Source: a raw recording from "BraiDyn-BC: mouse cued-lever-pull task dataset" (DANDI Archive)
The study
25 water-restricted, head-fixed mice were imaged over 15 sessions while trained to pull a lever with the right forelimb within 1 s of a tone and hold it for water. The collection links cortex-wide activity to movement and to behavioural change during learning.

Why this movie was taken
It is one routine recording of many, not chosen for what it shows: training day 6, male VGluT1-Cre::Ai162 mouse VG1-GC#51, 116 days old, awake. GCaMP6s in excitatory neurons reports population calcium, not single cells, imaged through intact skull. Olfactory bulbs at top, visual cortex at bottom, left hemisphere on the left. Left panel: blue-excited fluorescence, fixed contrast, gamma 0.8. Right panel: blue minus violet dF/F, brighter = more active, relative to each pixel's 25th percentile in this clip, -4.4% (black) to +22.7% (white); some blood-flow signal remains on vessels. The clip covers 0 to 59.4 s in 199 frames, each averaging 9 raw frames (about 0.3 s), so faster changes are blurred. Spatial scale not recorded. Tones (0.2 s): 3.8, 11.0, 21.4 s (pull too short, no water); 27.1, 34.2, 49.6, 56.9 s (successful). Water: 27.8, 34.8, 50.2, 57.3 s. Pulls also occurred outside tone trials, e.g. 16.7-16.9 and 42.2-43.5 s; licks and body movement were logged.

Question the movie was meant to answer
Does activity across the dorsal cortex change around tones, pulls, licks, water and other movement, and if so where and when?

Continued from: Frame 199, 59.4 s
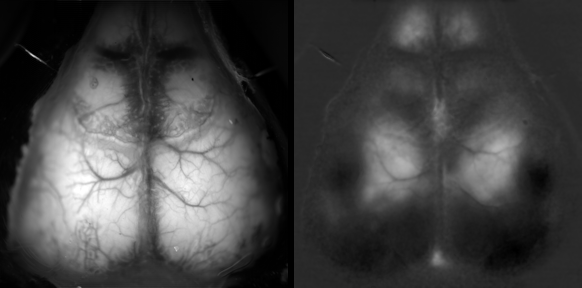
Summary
The dorsal cortex of this mouse works as linked excitatory networks whose pooled calcium shifts between a few bilateral patterns. Frontal-motor and lateral somatosensory cortex, probably including whisker or face territory, often fire first (27.6, 50.1 s). Medial limb-trunk cortex then stands out, growing (37.2, 59.4 s) or persisting while frontal and lateral areas fall (17.4, 51.6 s). Posterior cortex sometimes follows (24.0, 31.2, 45.3 s), but not after the 49.6 s trial, when most of the cortex fell quiet by 53.7 s. Much of this sequence accompanied failed trials, rewarded trials and uncued pulls near 16.7 and 42.2 s. Limb-trunk activity follows logged body movement (r about 0.8 over 2 s bins), and does so in a resting recording of this mouse without pulls or licks (r about 0.65) and on training day 13 (about 0.9), so it is best read as movement- or posture-related. Bilateral volleys without a tone, water, pull or lick also swept much of the cortex at 9.6 s and posterior cortex at 18.3 s; the resting recording contains a very similar volley that also spares limb-trunk cortex, so these do not need the task. Negative troughs may combine reduced firing, inhibition and imperfectly corrected blood volume, but several lift within one or two frames (14.7, 25.2, 39.3, 54.0 s), too abruptly for blood volume alone.

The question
Partly. Activity clearly changes around trials and pulls. Frontal cortex rose within about 0.2 to 0.6 s of all seven tones, most sharply at 49.8 s, but pulls or licks began 0.1 to 0.4 s after each tone, so sound and action cannot be separated. Frontal cortex was already rising before the 56.9 s tone (56.4 s); an earlier rise at 26.4 s had mostly faded before the 27.1 s tone, and a separate one came with the pull at 27.6 s. The 42.2 s pull engaged limb-trunk and then frontal cortex without a cue (41.7–42.9 s). Frontal activity strengthened after water at 28.2 and 35.1 s, but pulling and licking were under way, so no distinct reward response can be isolated. No consistent left forelimb-motor bias appeared. The clearest link is between other body movement and bilateral limb-trunk cortex. Few trials with 0.3 s averaging cannot separate sound, action, reward and arousal.

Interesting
1. Left limb-trunk cortex peaked before the right, by 0.3 to 0.9 s, after the 3.8, 34.2 and 49.6 s tones, so reward is not needed for this order; both sides peaked together at the uncued 42.2 s pull, and the last trial was cut off before the right peaked. Right-forelimb drive followed by bilateral posture is possible. The order is weakly supported, its cause uncertain. Limb tracking, left-lever sessions and unaveraged frames could test it.

2. Visual activity sometimes surrounded a dim centre (9.3, 10.2 s). Higher visual areas or the margins of primary visual cortex might be active while its centre is suppressed. The pattern is fairly clear, its explanation uncertain. Retinotopic mapping, eye tracking and separate inspection of the violet channel could test it.

3. The olfactory bulbs tended to follow frontal cortex by about 2 s in this clip (37.2, 43.8–45.3, 51.0 s), though they were active together at 0.0 and 42.3 s. That lag was not clear in the resting or day-13 recordings, whereas bulb activity rose with body movement in all three. Sniffing may change with movement. The movement link is moderately certain, the cause speculative. Nasal airflow recording, with odour-controlled air and blocked nostrils, could separate sniff-driven activity from blood flow or movement.

